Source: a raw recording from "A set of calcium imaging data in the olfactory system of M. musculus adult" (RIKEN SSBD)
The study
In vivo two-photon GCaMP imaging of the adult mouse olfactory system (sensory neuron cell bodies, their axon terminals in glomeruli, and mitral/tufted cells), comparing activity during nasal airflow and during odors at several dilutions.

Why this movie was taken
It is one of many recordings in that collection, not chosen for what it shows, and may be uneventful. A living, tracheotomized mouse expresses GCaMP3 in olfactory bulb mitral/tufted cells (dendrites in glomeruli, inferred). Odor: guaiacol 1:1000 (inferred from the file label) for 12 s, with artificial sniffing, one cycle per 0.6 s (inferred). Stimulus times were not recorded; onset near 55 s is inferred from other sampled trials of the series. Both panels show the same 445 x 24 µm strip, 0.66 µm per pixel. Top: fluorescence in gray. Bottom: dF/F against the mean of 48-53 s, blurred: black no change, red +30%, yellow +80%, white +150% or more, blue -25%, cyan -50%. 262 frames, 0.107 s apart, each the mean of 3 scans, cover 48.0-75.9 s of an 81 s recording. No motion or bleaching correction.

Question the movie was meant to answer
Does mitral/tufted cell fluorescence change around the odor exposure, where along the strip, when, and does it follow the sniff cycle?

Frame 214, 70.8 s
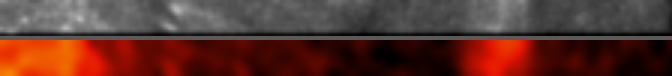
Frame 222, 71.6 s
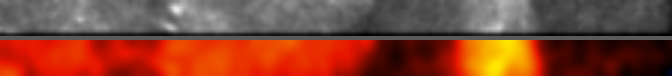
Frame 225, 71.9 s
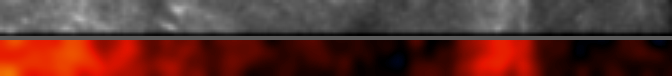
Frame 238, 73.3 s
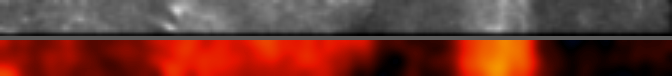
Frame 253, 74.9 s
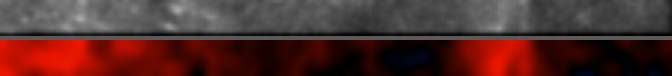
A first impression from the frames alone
After odor, the airflow-driven mitral/tufted territories answer each sniff more strongly than before odor, while the most odor-driven territory is silent. Seen: from about 68 s the farther territory swings roughly between 25-35% and 55-70% every 0.6 s, and the territory before the gap between about 5-10% and 30-37%. Before odor both swung about 20 points. The core, which passed +150% in odor, stays within about 10% of baseline and near zero by the end. Inference: the after-effect follows each glomerulus's airflow sensitivity, not its guaiacol response. That fits raised gain for airflow input (disinhibition or lasting excitability) better than residual guaiacol. Two rivals remain: a trace of odor to which the farther glomerulus is especially sensitive, and cooperative GCaMP3 turning the same calcium step into a larger swing when resting calcium is raised. The second is plausible because the gain is larger where the mean level is higher.

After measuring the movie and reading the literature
Sniff responses double after an odor ends
In all four recordings of one field, for at least eight seconds after an odor is turned off two patches of the mouse olfactory bulb answer each puff of nasal air about twice as strongly as before the odor, while the patch the odor drove hardest returns almost to its earlier state; whether this is a lasting neural change or leftover odor cannot be told.

Cause first: no odor sensor, blank, dose series or sensory-terminal recording was available, so whether a neural change or leftover guaiacol produces this is untested.

Mitral/tufted glomeruli in this strip follow the artificial sniff before odor. After twelve seconds of guaiacol, two of five territories answer each sniff about twice as strongly, in four of four trials of one field: before-gap goes from about 15 to 28 points, far from about 17 to 38, while the core, the most odor-driven, goes from 5.5 to 7. The gray panel gives the same ratios (1.73-1.96, 1.96-2.32 and 1.16-1.31; null 0.92-1.18). At block level 72 of 72 before-gap and far block-trials exceed 1.4, against 9 of 100 elsewhere, where pre-odor noise alone gave 9.

Timing adds to the first reading. The far phase advances about 30 degrees in odor and returns to airflow phase afterwards with the swing still doubled; the added response is about 45 degrees away from the added odor response. The first post-odor sniff there rises 2-6 points, the next 37-39, in four of four trials. Correcting for decay makes that first sniff 0.6-0.93 of its pre-odor size, not absent (two trials printed); the next is about doubled.

Several measurements go against a simple story. Before-gap keeps an intermediate phase, as leftover odor could give, and its first post-odor sniff is already enlarged. The left territory, which the first reader omitted, has a pre-odor swing above the core's and a 43-57% elevation afterwards, but no larger swing. So gain follows airflow response in before-gap and far, not everywhere, and five territories are few.

Indicator non-linearity is not rejected by settled post-odor cycles, which lie near one curve per territory. It is made unlikely because the far territory's first post-odor sniff has swing 8-19 where that curve predicts 28-33, and the core shows 5-12 where 19-31 is predicted, although falling signal weakens those cycles. A general airflow increase does not fit ratios from 2.2 to below 1. Averaging and blur act equally before and after.

I put a lasting neural state at about 45% and residual odor at 40%. The nearest paper I opened, PMC13066794, reports persistent inverted afterimages in mitral/tufted glomeruli; Patterson 2013, not opened, describes an odor afterimage. What is left as new is the per-sniff doubling at or near airflow phase. The probable source paper (Iwata 2017, inferred) was unreadable and may plot these traces.

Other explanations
1. Residual guaiacol in tubing, nose or mucus (about 40%). For: low volatility (general knowledge); before-gap phase partly shifted toward odor; left decays slowly; low dose could itself delay phase. Against: far shows an unamplified first sniff then a doubled one, and its added response is at airflow phase; the core, strongest in odor, is near baseline by 68.6 s. Not excluded: the core may be less sensitive, and dose-dependent suppression could give the dip.
2. Cooperative GCaMP3 (about 8%). For: in far and before-gap, post-odor swing lies close to the line between pre and late odor (mean excess 3.4 and 1.9 points), as one concave curve per territory would give; that test fails to reject it. Against: the first post-odor sniff in far has swing 8-19 where that curve predicts 28-33 at the same mean (4 of 4 trials); the core at mean 34-65% has swing 5-12 where 19-31 is predicted, so raised fluorescence alone does not enlarge the swing; left likewise. The falling signal in those cycles weakens this, and the core and left are other territories.
3. Stronger airflow or a valve gap (about 6%). A general flow increase should scale all territories; ratios run from about 2.2 to below 1. A valve gap could contribute to the small first far sniff, though before-gap still rises about 20 then.
4. Drift, bleaching, averaging, display (under 1%). Averaging three scans (0.107 s) and blur act equally before and after; both panels give the same ratios; clipping at +150% touches only early odor in the core. The 48.0-75.9 s excerpt hides how the effect ends.

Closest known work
Nearest opened: PMC13066794 (iScience 2026; passages): mouse mitral/tufted glomerular dendrites, GCaMP6f, awake, 5 s odors; persistent OFF responses form an inverted afterimage anticorrelated with the ON response. Same: lasting post-odor state that differs by glomerulus. Different: here the after-effect territories were also excited by odor, airflow is artificial and each sniff is resolved. Left as new: a doubled per-sniff response at (far) or near (before-gap) airflow phase, which the passages read do not report.
Patterson, Lagier and Carleton 2013, PNAS (not opened; citation): odor afterimage, probably the closest older precedent.
PMC3578271 (passages): OFF responses in 3% of juxtaglomerular cells and 2% of glomerular regions; transient, no sniff gain.
PMC6397952 (passages): M/T responses depend on the concentration in the previous sniff; shorter stimuli, spikes, no lasting gain.
PMC7378796 (passages): baseline sniff locking; no after-odor gain in the terms searched.
PMC5719977 (opened, no match to terms): adaptation to background odors.

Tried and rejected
"Nearly skipped sniff": narrowed after decay correction to a sniff of 0.6-0.93 pre-odor size. Uniform airflow change. A single strip-wide gain-versus-mean curve (core and left fall below it); one curve within far or before-gap alone is not rejected by settled cycles. A scaled residue of the odor response in far. Exponential decay times for far (13-23 s) are scattered and not used. Left rises by trough and peak are biased by its decline and shifted phase, so harmonic fits are used. Dose test impossible: all movies are one dose.

